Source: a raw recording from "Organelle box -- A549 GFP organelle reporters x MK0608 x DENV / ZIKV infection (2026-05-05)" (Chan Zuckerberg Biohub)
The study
Live A549 human lung adenocarcinoma cells, each well carrying one GFP organelle marker and one mCherry virus reporter, are imaged with or without dengue or Zika virus and with the viral replication inhibitor MK-0608 or its solvent DMSO.

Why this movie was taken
It is one of 16 fields of the Zika plus DMSO well; companion wells with this marker are uninfected, with DMSO or 30 µM MK-0608. Top left: GFP-TOMM20 (mitochondrial outer membrane), maximum projection that may not span the whole cell depth. Top right: label-free phase, one plane. Bottom left: mCherry pAL17, a ZIKV translocation sensor; from general knowledge, not the record, such sensors are ER-anchored and designed to enter the nucleus when cut by viral protease. Bottom right: merge, GFP green, mCherry magenta. Spinning-disk confocal, 0.353 µm per pixel. Four frames, 0, 6, 12 and 18 h after the first; filming began a few hours after virus was added, dose not given. Gamma 0.7, fixed contrast, brightest parts can saturate; no bleaching, drift or focus correction. Cells can move, divide or detach unseen between frames. Nobody chose this field for what it shows.

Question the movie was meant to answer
Do the sensor's distribution, the mitochondria and the cells' appearance change over 18 h in the Zika-treated well, and in which cells?

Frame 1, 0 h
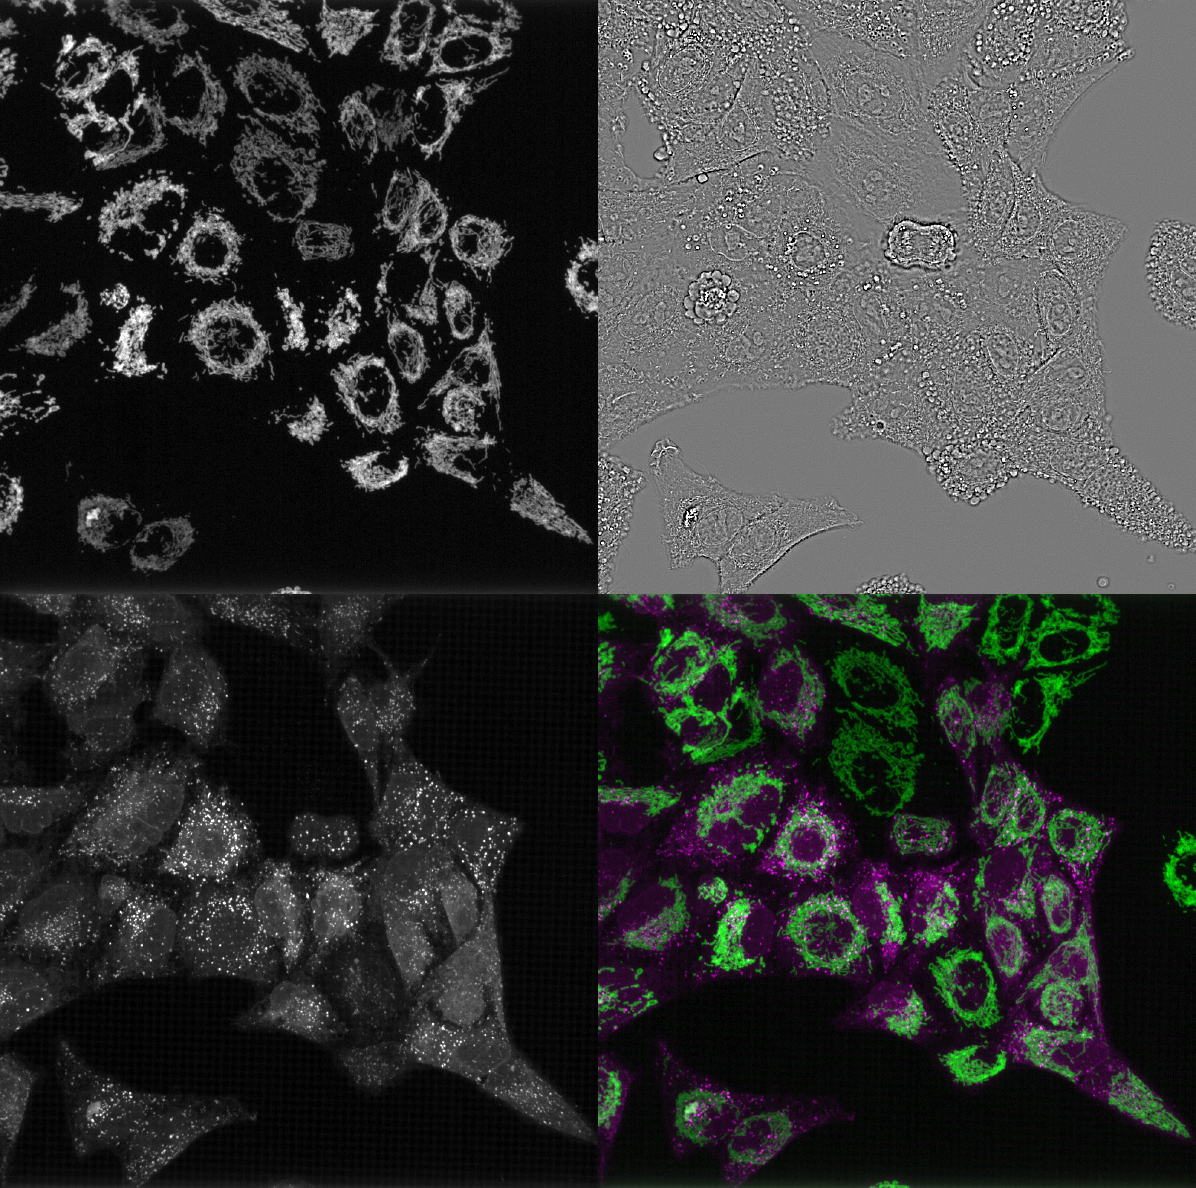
These A549 lung epithelial cells report on two things: TOMM20 marks the outer membrane of the mitochondria, which supply ATP and carry antiviral signalling, and pAL17 reports on Zika protease. Zika translates its polyprotein at the ER, where NS2B-NS3 cuts it; the sensor is designed to be cut there too and release mCherry to the nucleus. The experiment asks whether that shift occurs over 18 h, in which cells, and whether mitochondria and cell health change with it.

At this early stage most cells are spread in a cohesive sheet, and no cell shows sensor clearly concentrated in its nucleus. The sensor is mostly cytoplasmic haze and bright puncta, perhaps aggregates or lysosomal mCherry. Some cells already have diffuse signal over the nucleus, so each cell needs its own baseline. Expression is uneven: two large upper-central cells and several near the upper right have mitochondria but almost no sensor, so they could be infected without reporting it.

Mitochondria form perinuclear networks, threadlike in many cells and shorter or clumped in others. One rounded, pinched cell with two internal bands is probably in late mitosis; a small blebbed cell with compact mitochondria is probably dying. Neither can be attributed to virus yet.

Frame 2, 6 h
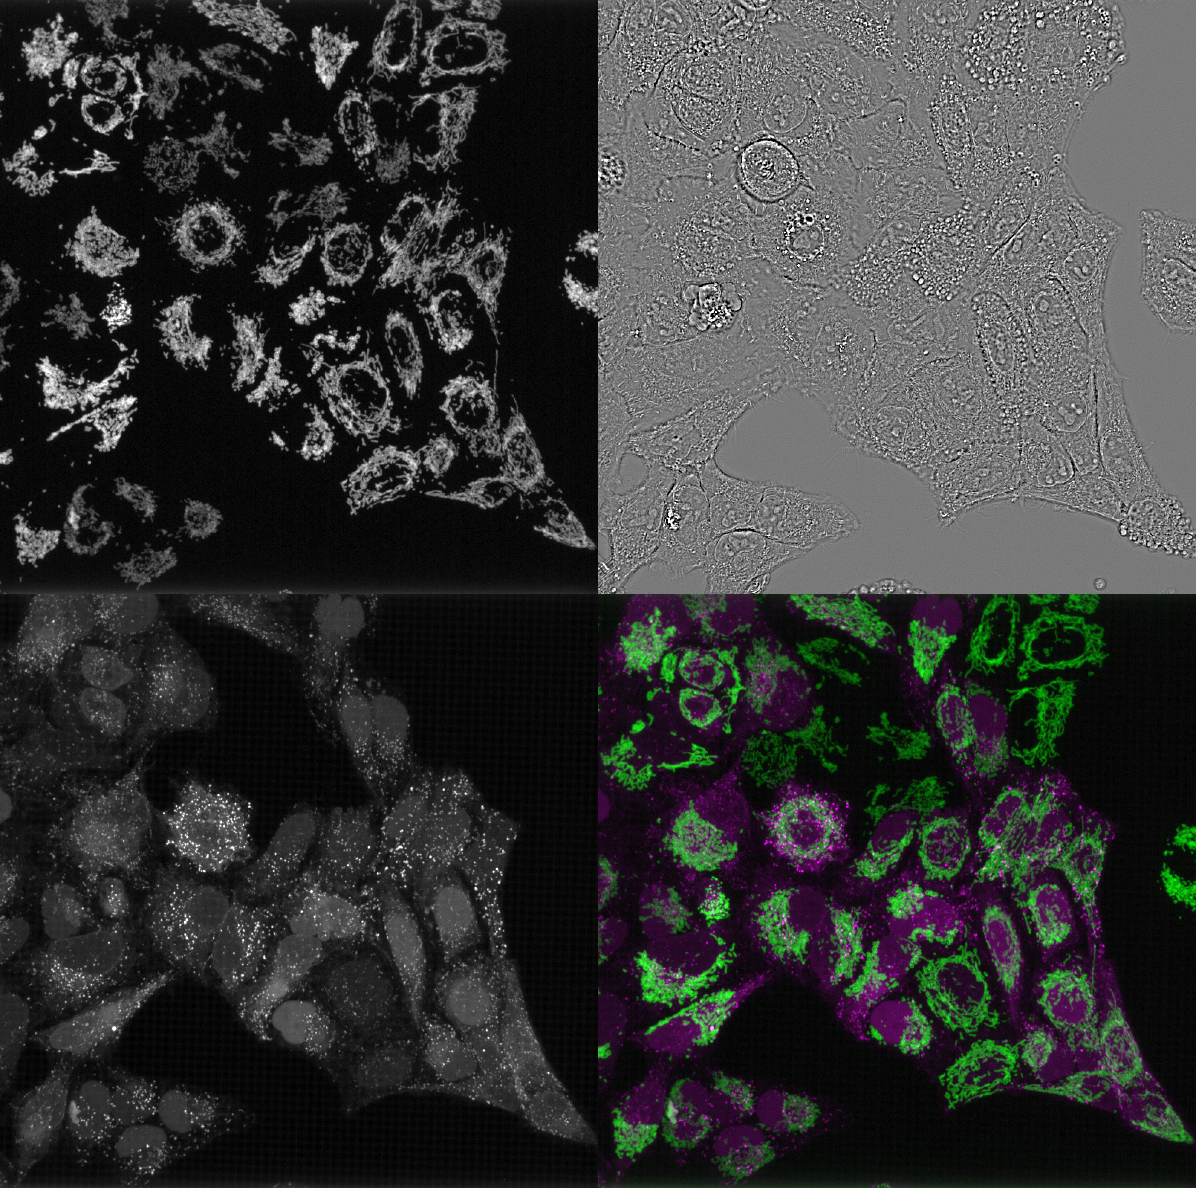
The first reporting cells have begun to hold smooth mCherry in their nuclei, the pattern expected if NS2B-NS3 is cutting pAL17 and freeing its mCherry. Oval or notched nuclei stand out above the cytoplasm along the right side of the sheet, at its lower edge, near the top and in the lower-left cluster, the clearest at about three to five times the nearby cytoplasm, so viral translation is probably under way in them. The shift is still early: many other nuclei are only about twice their surroundings, which nuclei in companion uninfected fields also reach, so these cannot yet be scored. The strongly punctate cell left of centre and the two cells just below it show no comparable nuclear filling, and low-sensor cells remain uninformative.

Mitochondria have not shifted uniformly: nuclear-sensor cells include one with threads and others with short, beaded or ring-like organelles, forms already present at 0 h. The early blebbed cell still looks shrunken, its mitochondria now bright fragments, supporting death.

The sheet otherwise looks healthy and has spread. The earlier mitotic figure is gone and two adjacent cells lie in its place, so it probably divided; a low-sensor cell has rounded, probably for mitosis.

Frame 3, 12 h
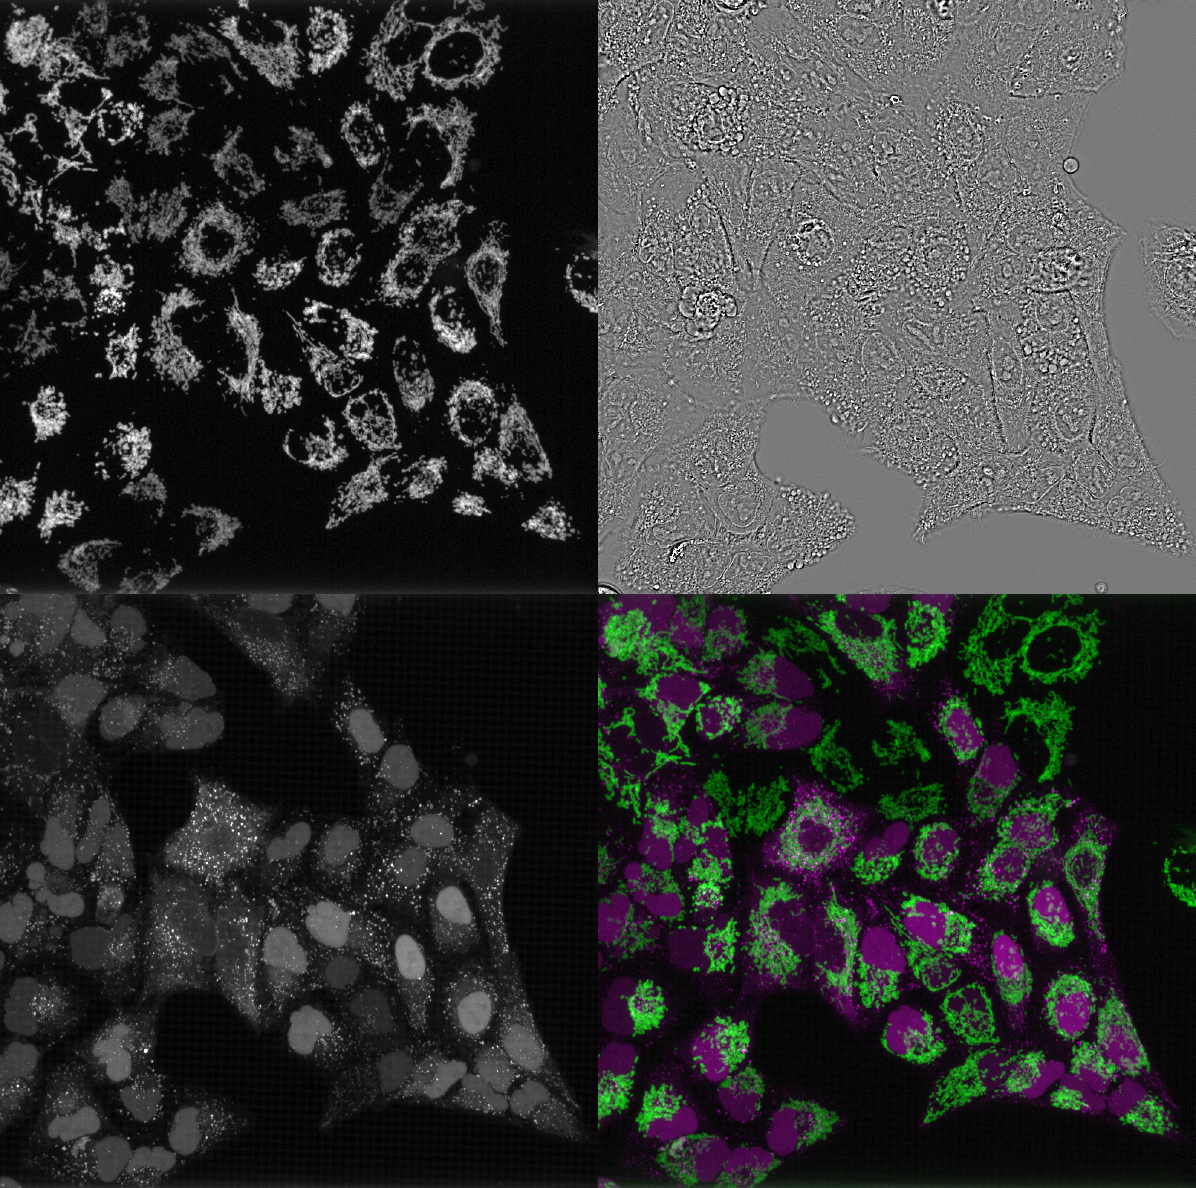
The sensor has moved decisively into nuclei in most reporter-bearing cells. Their nuclei are now smooth and typically four to five times brighter than the nearby cytoplasm, brightest in several cells of the right-centre sheet, while the cytoplasmic haze has thinned. Loss from one compartment with gain in the other fits continuing NS2B-NS3 cleavage of pAL17 better than simple reporter build-up, and companion uninfected fields at this time show neither change. The strongly punctate cell, the two neighbours below it, a cell at the top of the sheet and a spindle cell at the right edge still have no more sensor in the nucleus than in the cytoplasm, so they are probably uninfected or lagging.

The converted nuclei are also changing shape: several, mainly on the left, are now cleft, kidney-shaped or drawn into chains of lobes, where only a few were notched before.

Mitochondria along the right and lower sheet have shortened: long threads at 6 h are now mostly rods and granules, perhaps from altered fission-fusion or stress. The spindle cell keeps threads, but some low-sensor cells also have short mitochondria, and uninfected fields show a similar modest dip over this interval, so the link to cleavage is loose.

Several cells look more granular or vesicle-rich, yet the sheet stays attached, without widespread death. The rounded low-sensor cell is gone; nearby spread cells with dim TOMM20 may be its daughters.

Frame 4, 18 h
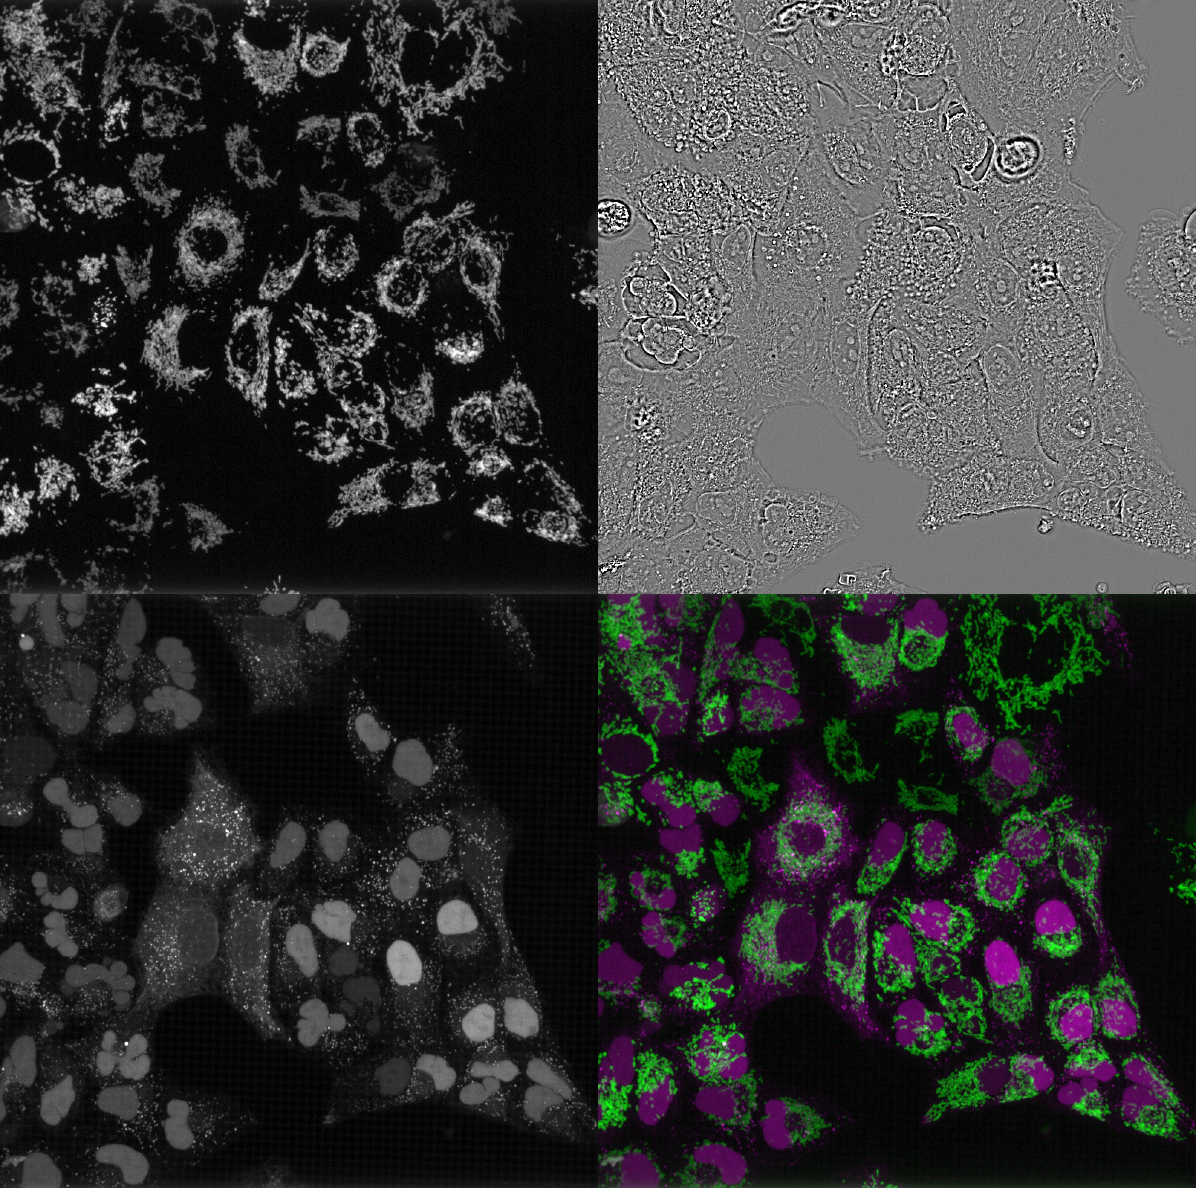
Infection now shows less in new cells converting than in the build-up of freed sensor and the remodelling of cells already reporting. Most already had mCherry-filled nuclei at 12 h and still do, but nearly every nucleus that can be followed in the top, centre and right of the sheet has brightened, commonly by about a quarter, consistent with continuing cleavage. Many nuclei, especially on the left side of the sheet, are now kidney-shaped or multilobed, roughly twice as many as at 12 h, with mitochondria often nestled in the indentations. In other work on Zika-infected A549 cells, replication vesicles gather on one side of the nucleus inside a vimentin cage (PMC13288479); such a mass pressing on the nucleus is a plausible but unproven cause here.

The strongly punctate cell, its two lower neighbours, the cell at the top and the right-edge spindle cell still hold no clear nuclear excess of sensor and keep mostly smooth nuclei. Mitochondria in many reporting cells have broken down further into rods and granules, beyond anything in the uninfected fields, while the spindle cell and the punctate cell's lower neighbours keep threads or dense networks.

Large vacuole- or bleb-like bodies now surround lobed nuclei in cells on the left and lie beside nuclei near the upper right. Zika can swell the ER into vacuoles that precede paraptosis-like death (PMC6971992), a possible reading. Two rounded, refractile cells, dying or mitotic, have also appeared. Most of the sheet remains attached, so cytopathic damage is limited at 18 h.

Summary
Zika makes its polyprotein at the ER, where NS2B-NS3 cuts it. The same protease should cut pAL17 and free mCherry to enter the nucleus, so nuclear mCherry is an indirect readout of viral translation. At 0 h these A549 cells held the sensor mainly as cytoplasmic haze and puncta, with some diffuse signal over nuclei. At 6 h the shift was just starting, clear in a few nuclei and doubtful in many. By 12 h most reporting cells had filled nuclei and thinner cytoplasm, which fits movement of mCherry between compartments better than simple build-up. By 18 h few new cells had converted, but most filled nuclei had brightened, and lobed or kidney-shaped nuclei, a few at 6 h and several at 12 h, had become common on the left. Three neighbouring cells left of centre, one at the top and a right-edge spindle cell never converted. Mitochondria shortened to rods and granules, unevenly, with connected networks about a third smaller at 18 h than at 0 h. Vacuole- or bleb-like bodies and rounded cells appeared by 18 h, but most of the sheet stayed attached.

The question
The movie, read with its companion fields, answers it largely. The sensor clearly changes: the shift begins by about 6 h, covers most reporting cells by 12 h and strengthens to 18 h, when a typical filled nucleus is about six times its surroundings. Three uninfected fields, two with DMSO and one with MK-0608, show no such conversion through 18 h, and a second field of the Zika well repeats it, so time, illumination and reporter build-up are poor explanations. The unconverted cells in the same field agree. Mitochondrial shortening is supported at 18 h, when networks in both Zika fields are smaller than in any of the three uninfected ones, but not at 12 h, when uninfected fields dip too; some low-sensor cells share it. Appearance changes late, through nuclear lobing and, at 18 h, vacuolated or rounded cells. Low-sensor cells in the lower sheet show faint filled nuclei at 12 to 18 h, so they are probably reporting too; those without detectable mCherry cannot be scored. These are single wells, and the MK-0608 well here is uninfected, so whether blocking replication prevents the shift needs an infected, drug-treated well.

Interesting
First, the brightest nuclei are not the lobed ones: the five brightest at 18 h stay oval, while many dimmer left-side nuclei are lobed. Brightness also depends on how much sensor each cell expresses. Lobing could mark later infection, a one-sided replication mass, failed division or early death. Vacuoles surround some lobed nuclei at 18 h, but at least one nucleus on the left was lobed at 12 h before they appeared. I am confident of the shapes, not the cause. Frequent imaging with a DNA dye, then staining for NS3, dsRNA and vimentin, would separate these.

Second, three adjacent cells left of centre resist conversion together through 18 h. They may be uninfected, share a poorly cleaved sensor, or be protected by interferon. The pattern is clear, but two isolated cells also resist, so chance clustering is possible. Viral RNA FISH with an interferon-response stain, with and without a JAK inhibitor, would test this.

Third, sensor puncta thin out by about 30% per cell area in the Zika fields but persist in the unconverted cells. Uninfected fields also lose 11 to 19%, so only part of the loss goes with infection. The puncta may be a cleavable store, or lysosomal mCherry lost by turnover. My confidence is low to moderate. A lysosome or ER co-label and a protease-resistant sensor would distinguish them.

